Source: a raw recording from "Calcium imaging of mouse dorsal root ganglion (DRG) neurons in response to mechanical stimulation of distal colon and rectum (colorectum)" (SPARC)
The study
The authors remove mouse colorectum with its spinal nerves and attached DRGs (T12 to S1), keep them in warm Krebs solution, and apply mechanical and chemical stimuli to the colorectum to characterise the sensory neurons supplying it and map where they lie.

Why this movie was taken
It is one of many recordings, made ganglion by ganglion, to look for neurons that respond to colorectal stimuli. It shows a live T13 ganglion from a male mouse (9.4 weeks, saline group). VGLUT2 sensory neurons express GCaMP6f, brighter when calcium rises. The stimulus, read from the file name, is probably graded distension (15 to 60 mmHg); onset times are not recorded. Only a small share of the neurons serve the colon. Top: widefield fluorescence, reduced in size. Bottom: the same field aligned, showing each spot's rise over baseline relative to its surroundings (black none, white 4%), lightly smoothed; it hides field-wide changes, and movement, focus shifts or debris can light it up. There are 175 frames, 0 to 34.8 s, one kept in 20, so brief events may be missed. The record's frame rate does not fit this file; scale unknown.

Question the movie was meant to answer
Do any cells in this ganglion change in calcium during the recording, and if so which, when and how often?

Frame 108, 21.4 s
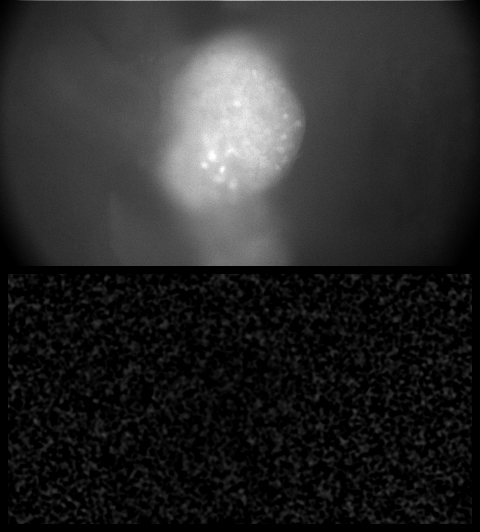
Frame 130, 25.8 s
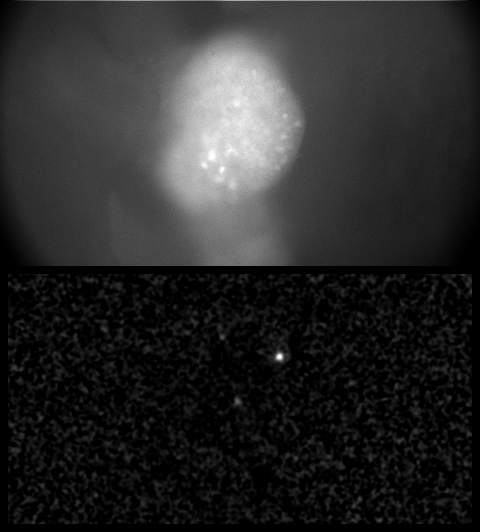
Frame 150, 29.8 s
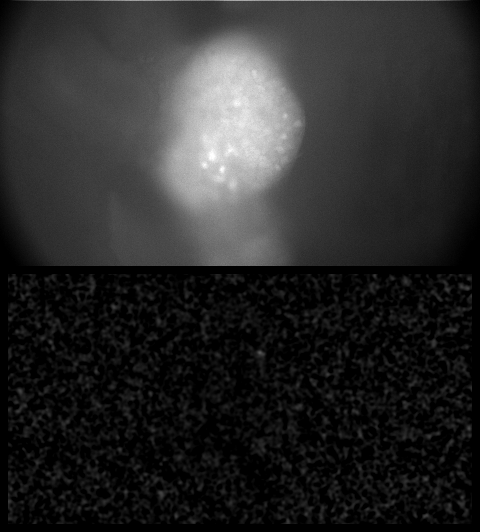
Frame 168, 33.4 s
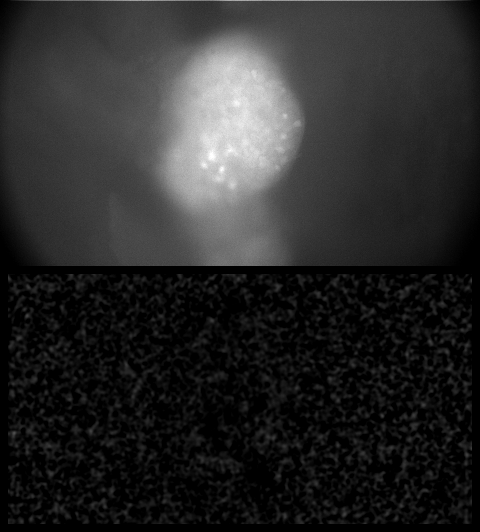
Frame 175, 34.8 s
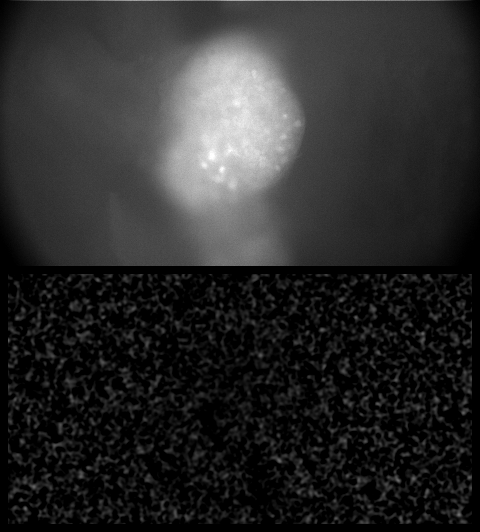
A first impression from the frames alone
One neuron fires a single stepwise train at nearly the same time as in another distension run. Seen: the soma is at baseline at 23.6 s, raised by 24.2 s, pauses near 24.8 s, climbs again to about 5.5% at 26.0 s, and clears by about 28.5 s. It shows no earlier transient. From the summary: in the other distension recording of this ganglion the same cell also fires once, peaking at 25.6 s, and it is silent at that time in a shear recording. Inference: one late event at a matching latency fits a colon afferent that needs high pressure, and the climb with a pause could follow two pressure steps or a dynamic then a sustained phase. Of all the cells here it is the best candidate for a stimulus-driven one. Two runs can match by chance.

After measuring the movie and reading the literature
Neuron fires at same time in two distensions
One of 11 active nerve cells compared fired a single burst at almost the same moment in two colon-distension recordings, but the burst began before the nearest tissue jump and did not return around the last one, so what drives it remains untested.

What cannot be tested comes first. There is no valve log, no full-rate trace, no third comparable run and no colon label, so the cause of this event is open. No T13 population locking to the recovered clock was found either.

The observation holds. A compact soma near the right edge of the ganglion is quiet for 23 s, rises from about 24.0 s, reaches about 6% at 26.0 s and is back at baseline by 28 s. It is in the raw top panel, with no motion dipole or saturation, so the smoothed lower panel did not create it. One frame in 20 was kept, so single spikes cannot be resolved. The 'pause' at 24.8 s is about one noise sd, coincides with a ganglion jump and is absent from the repeat; it should not be read as two pressure steps.

The same soma fires once in the other distension recording, from 24.4 s, peaking at 25.4 s. It is 1 of 11 active spots whose trace matches between runs (family-wise p = 0.006), although onset agreement alone is weaker (about 0.05 for one cell). The rig can image two focal planes at once, but field flicker is not shared between the movies and ten spots do not match, so two acquisitions are likelier.

Both runs show tiny ganglion jumps at the same seven times, 7 of 7 within a frame. They therefore share a schedule. The target's threshold crossing precedes the 24.8 s jump in 2 of 2 runs; its steepest rise precedes it in only 1 of 2. In an S1 control, 11 of 12 rises come 0-6 frames after a step-on jump and none before. The target is silent around the last jump. The S1 phase ratio suggests that distension fills the long phases; the cell would then start late in step 3, peak in the gap and ignore step 4. That assignment is inferred, and the missing first jump at 1.8 s speaks against it. On the opposite reading the cell fires about step 3 and ignores the opening of step 4. Neither matches the paper's high-threshold class (30, 45 and 60 mmHg), though desensitisation could rescue it.

In the shear run the soma is silent at this time but starts to rise in the last second, so it appears able to fire without distension.

I put a stimulus link of some kind at about 55% and coincidence at 35%. PMC7991386 is the nearest paper opened; what is left as new is one cell's repeated late event.

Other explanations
- High-threshold distension afferent (first reader): about 13%. For: late, single, time-matched events; if short phases are 'on', the second run's steepest rise is 1 frame after the jump, within the S1 range. Against: the main run leads by 2-4 frames; no response around the last jump. The paper's class answers 30, 45 and 60 mmHg.
- Delayed, contraction-driven or release-phase firing: about 40%. For: matched timing; surround brightness drifts up from about 21 s and drops at 27 s in both distension runs. Against: no colon record; once only; no lock of the seven detected rises to jumps (0 of 7 and 2 of 7, shift-null mean 1.1, maximum 4).
- Intermittent firing that coincided: about 35%. For: two runs; the cell was picked afterwards; it rises late in the shear run; other cells fire at unrelated times. Onset agreement alone has a single-cell p of about 0.05, not corrected for 11 spots. Against: whole-trace match, family-wise p = 0.006.
- One acquisition seen by two cameras, which the rig allows: about 7%. Against: flicker, other spots, and differing shape. Unsynchronised cameras and different focus remain a caveat.
- Motion, focus or processing artefact: under 3%. Rise begins before the jump, absent at similar jumps at 16.4 and 33.4 s, no dipole. The bottom panel is smoothed in time, but the event and its early start are in the raw top panel, which is reduced in size but not averaged in time.

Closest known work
- PMC7991386 (opened): nearest. Same rig, stimuli and ganglion level; describes distension-responsive classes. Left as new: only one cell's repeated late event that does not follow those classes' pattern, on an inferred clock.
- PMC6513768 (opened): GCaMP6f in L5-S1 ganglia, same 5-s steps, high- and low-threshold classes. Differs: lumbosacral only; no delayed firing in the passages read.
- PMC11017743 (search abstract only): spontaneous calcium transients in L4 DRG in vivo in an inflammation model. Same kind of event; different ganglion and preparation.
- PMC3791392 (search abstract only): stretch-activated firing of mouse colon afferent endings. Different recording site.

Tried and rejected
- A y-shift of about 1.5 px in full-field masks was rejected: image row 0 changes over the movie and probably contaminated the fit; box-limited registration shows no such shift.
- Registering lyr1_2 to the main field, including mirror flips, failed.
- One acquisition on two cameras: tested, not supported.
- Locking of the active spots' rises to the inferred jumps: tested, none found.
- Three searches for off-responses, contraction-driven or thoracolumbar high-threshold colon afferents gave no closer match in titles and abstracts; one read of an unrelated paper gave nothing.
- Could not be run here: full-rate traces, valve log, a third distension run of this plane.

